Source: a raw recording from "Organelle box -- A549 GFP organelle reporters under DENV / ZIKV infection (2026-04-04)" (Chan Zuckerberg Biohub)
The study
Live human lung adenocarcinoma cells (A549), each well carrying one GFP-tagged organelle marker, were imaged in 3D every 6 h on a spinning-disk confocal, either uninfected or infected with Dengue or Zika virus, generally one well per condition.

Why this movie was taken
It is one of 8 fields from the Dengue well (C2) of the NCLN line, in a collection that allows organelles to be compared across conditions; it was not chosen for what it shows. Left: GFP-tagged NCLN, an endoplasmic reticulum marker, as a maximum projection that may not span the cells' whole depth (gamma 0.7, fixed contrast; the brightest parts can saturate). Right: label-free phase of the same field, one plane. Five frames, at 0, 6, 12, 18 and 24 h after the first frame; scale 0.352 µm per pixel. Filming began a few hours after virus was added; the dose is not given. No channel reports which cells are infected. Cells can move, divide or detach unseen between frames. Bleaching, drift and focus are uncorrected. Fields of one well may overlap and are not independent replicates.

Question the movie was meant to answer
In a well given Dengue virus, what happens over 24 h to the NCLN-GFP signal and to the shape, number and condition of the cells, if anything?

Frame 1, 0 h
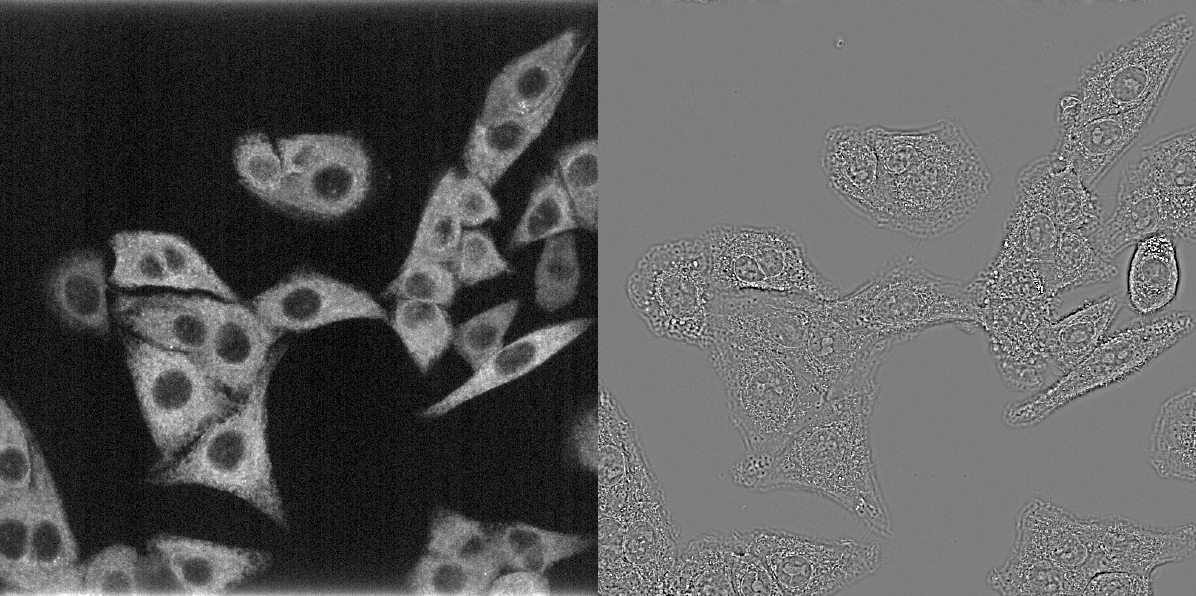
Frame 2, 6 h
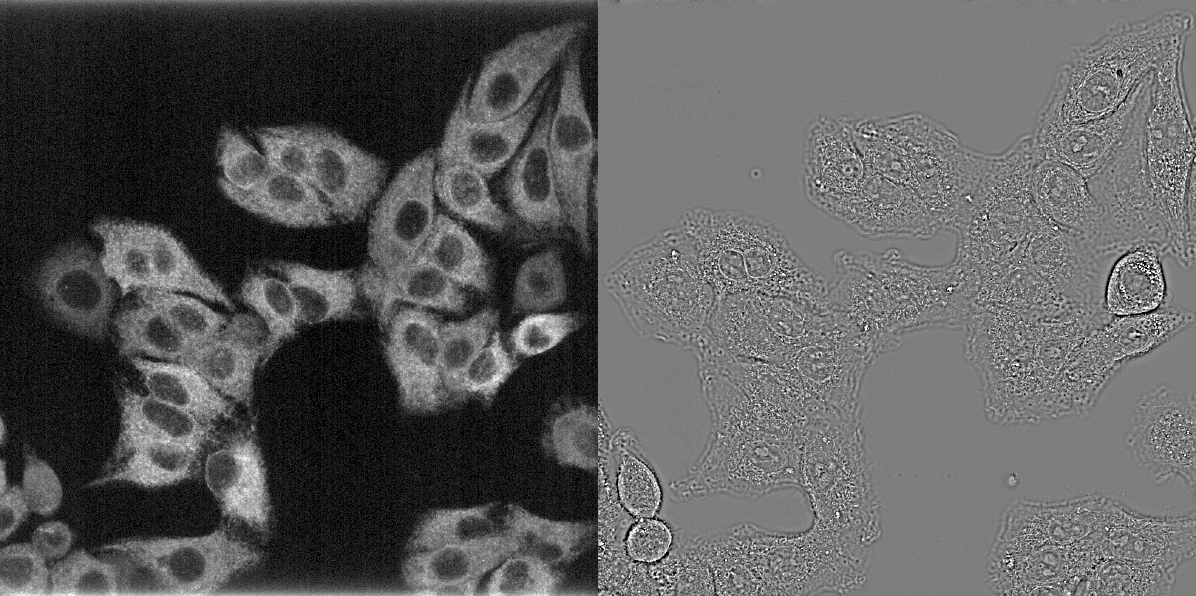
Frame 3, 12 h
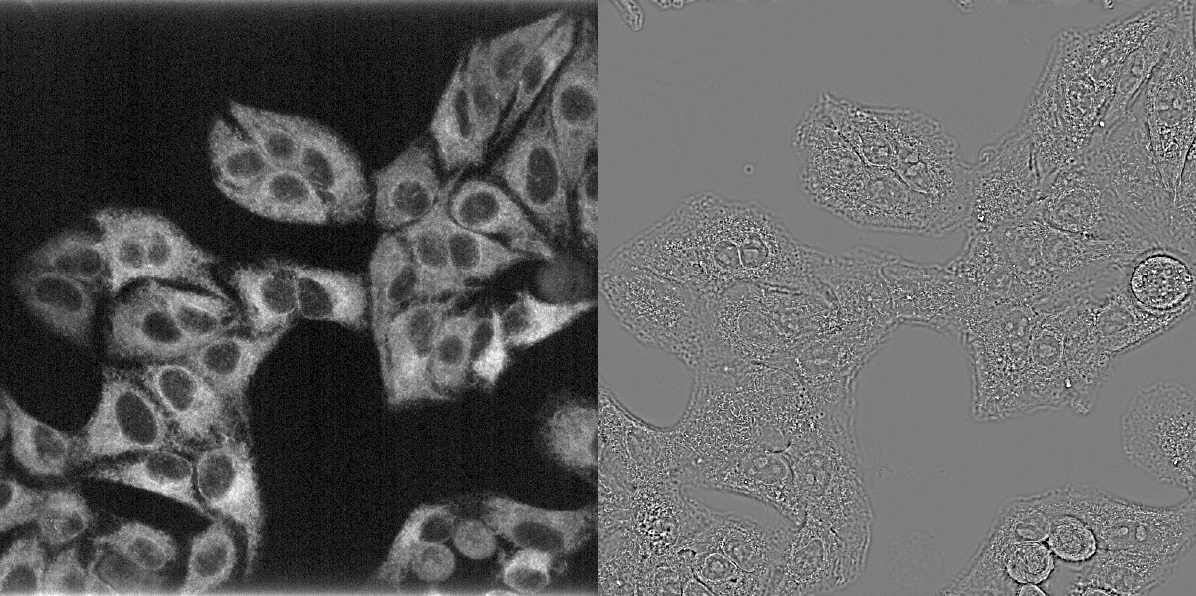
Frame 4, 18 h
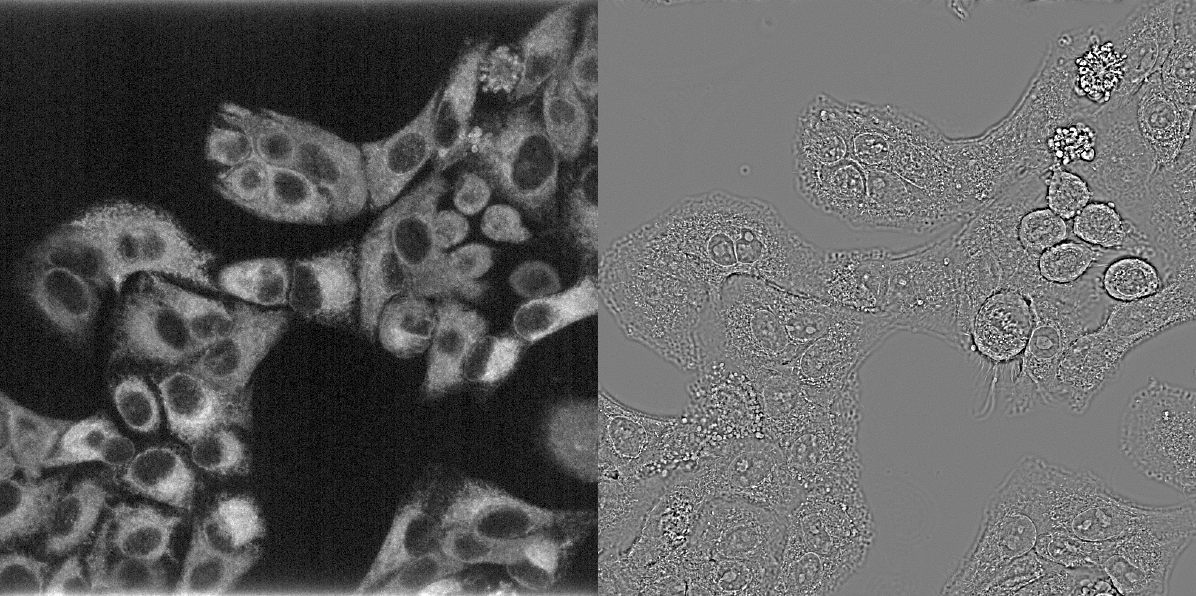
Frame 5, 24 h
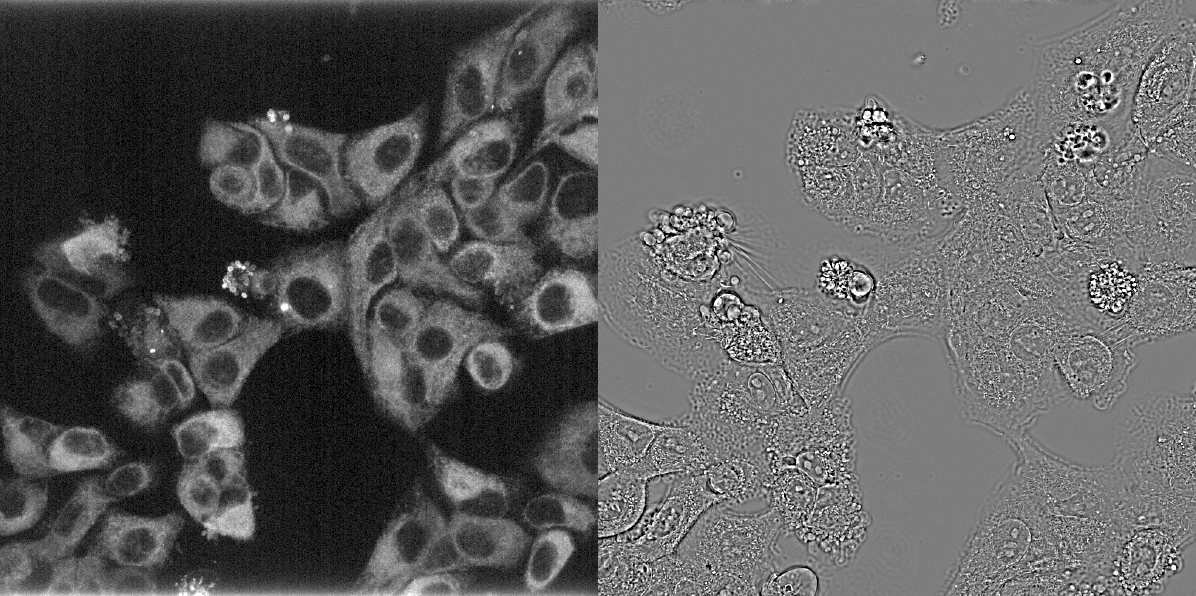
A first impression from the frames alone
ER masses share a direction: nuclei sit toward neighbours and ER toward the free or far side. Seen: at 6 and 12 h the lower-edge cell has its nucleus against the island and its dense NCLN facing open substrate. At 18 h several neighbouring cells in this island hold their NCLN masses on roughly the same side, toward the gap, and the bridge pair keep ER away from their shared contact. Some one-sided cells remain at 24 h. Established: contact and migration polarity can offset the nucleus from the cell centre. Inference: the one-sided ER that rose by 18 h may partly be tissue-level polarity or nuclear displacement rather than a viral replication compartment, which would not be expected to align between neighbours. Virus could still strengthen it.

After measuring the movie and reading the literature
Nuclei lean toward neighbours, with or without virus
Eighteen hours into filming, 24 of 29 measured cells in this dengue field had their endoplasmic reticulum on the side of the nucleus away from the nearest neighbour, but one of two uninfected fields showed the same lean (30 of 38 cells) and neighbouring cells did not share one common direction.

What could not be tested comes first: infection, centrosome, adhesion and dsRNA/NS3 are unmarked, so cause is open. The test for a shared direction could be run and came out against it.

The first reader saw nuclei toward neighbours and ER toward the free or far side, in a direction shared between cells, and suggested cell polarity rather than virus. Half of this holds.

The individual cells are real. The lower-edge cell keeps its nucleus against the island and dense NCLN outside at 6 and 12 h. The bridge pair have ER on their outer flanks at 12 and 18 h, though the bridge cell listed at 6 h leaned weakly the other way.

In 15 field-frames of six movies I compared ER direction with nuclei placed at random in the same outlines. In the main field ER points away from the nearest nucleus in 24 of 29 cells at 18 h, beyond the null; also at 0 and 12 h, but not at 6 or 24 h. The 0 h value was fragile to seed shifts; 18 h was stable. A cruder ring metric gave the opposite sign because it counted neighbours' cytoplasm, so the result depends on how cells are separated.

The shared direction is not there. Island cells point left and up as well as right, with resultant 0.04 at 18 h, and the bridge pair point in opposite directions. Neighbour agreement was negative at all five times in the main field, though weak alignment would be missed. ER faced open substrate only at 12 h, and not under a second edge definition; two of four island cells near open substrate faced it at 18 h.

The lean does not need the virus: uninfected_7 shows it at 0, 18 and 24 h (30 of 38 cells at 18 h). Uninfected_6 does not (34 of 54). Contact or sister-cell origin is inference.

This does not argue against a viral ER compartment. Dense one-sided cells rose from 5/61 to 27/94 in three dengue fields, and went from 12/59 to 12/101 in two uninfected fields (summed), but with one well each, uneven fields, 4/27 in Zika_4 and possible projection brightening of thick cells. The first reader's argument that viral compartments would not align between neighbours cannot be used, since they do not align.

The record is silent and no paper was found. The nearest opened work moves nuclei from a leading edge as ER accumulates; others report dense ER at concave edges, flavivirus ER compartments and dengue-linked ER rise. What is left as new is small.

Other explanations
1. Viral replication compartment adds to the one-sided ER mass (about 40% as a contributor to amount; compatible with the above). The needed test, dsRNA or NS3 staining per cell, cannot be run. For: cells with ER-side density >1.3x went from 5/61 at 0 h to 27/94 at 18 h in three dengue fields, and 12/59 to 12/101 in two uninfected fields (summed). Against: one well per condition; uneven by field (18 h 14/32, 5/24, 8/38; uninfected 5/58, 7/43); ZIKV_4 only 4/27; main falls to 10/38 at 24 h; uninfected_7 began at 8/23.
2. Migration polarity toward open substrate (about 15% as main cause). For: main 12 h (p 0.01), uninfected_7 24 h (p 0.01), uninfected_6 18 h (p 0.05). Against: the other 12 field-frames, p 0.16 or more.
3. Tissue-level shared polarity (about 5%). Against: island resultant 0.04 and no neighbour agreement at 18 h in any movie; limited power.
4. Segmentation geometry alone (about 20%). Splitting between two nuclei biases ER away from the neighbour. The null reproduces part (means -0.28 to -0.03, but +0.20 in DENV_6 at 0 h), yet uses outlines built from the real nuclei, so some bias may remain.
5. Rounding or dying cells: blebbed cells appear by 24 h; not measured separately.

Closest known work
Nearest opened: PMC9120458 (passages). In wound-edge fibroblasts the nucleus moves away from the leading edge as perinuclear ER accumulates. Same: nuclear offset with ER redistribution, no virus. Differs: fibroblasts, LPA wound assay, reference is the free edge. Left as new: only the count of ER direction against the nearest neighbour in A549 islands, with uninfected fields.
PMC12527913 (passages): dense ER lies toward the front at concave free edges in MDCK cells. Same: dense ER facing a gap. Differs: edge curvature; nearest neighbour not treated in the passages read.
PMC10754076 (passages): flavivirus gathers ER into perinuclear replication compartments. Same: dense ER beside the nucleus. Differs: ZIKV in the passages read; neighbours and free edges not treated there.
PMC9640912 (passages): perinuclear ER signal rises over 20 h of dengue infection. Same: virus and timing. Differs: amount, not direction.
Cadherin-dependent nuclear off-centring toward cell contacts is recalled from memory; searches did not return that paper, so it is only a lead.

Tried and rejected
Automatic detection of dark nuclei picked up gaps between cells and was replaced by hand seeds. A ring metric including neighbours' cytoplasm gave opposite signs (for example +0.40 toward the neighbour in the main field at 0 h and +0.30 in uninfected_7 at 18 h) and arrows that missed visible masses, so was dropped; this shows the sign depends on separating cells. Nearest-background edge distance counted thin corridors as free edge and was replaced by an open-gap definition. A larger robustness script returned nothing. The local-cluster scan printed only in part for the other movies.

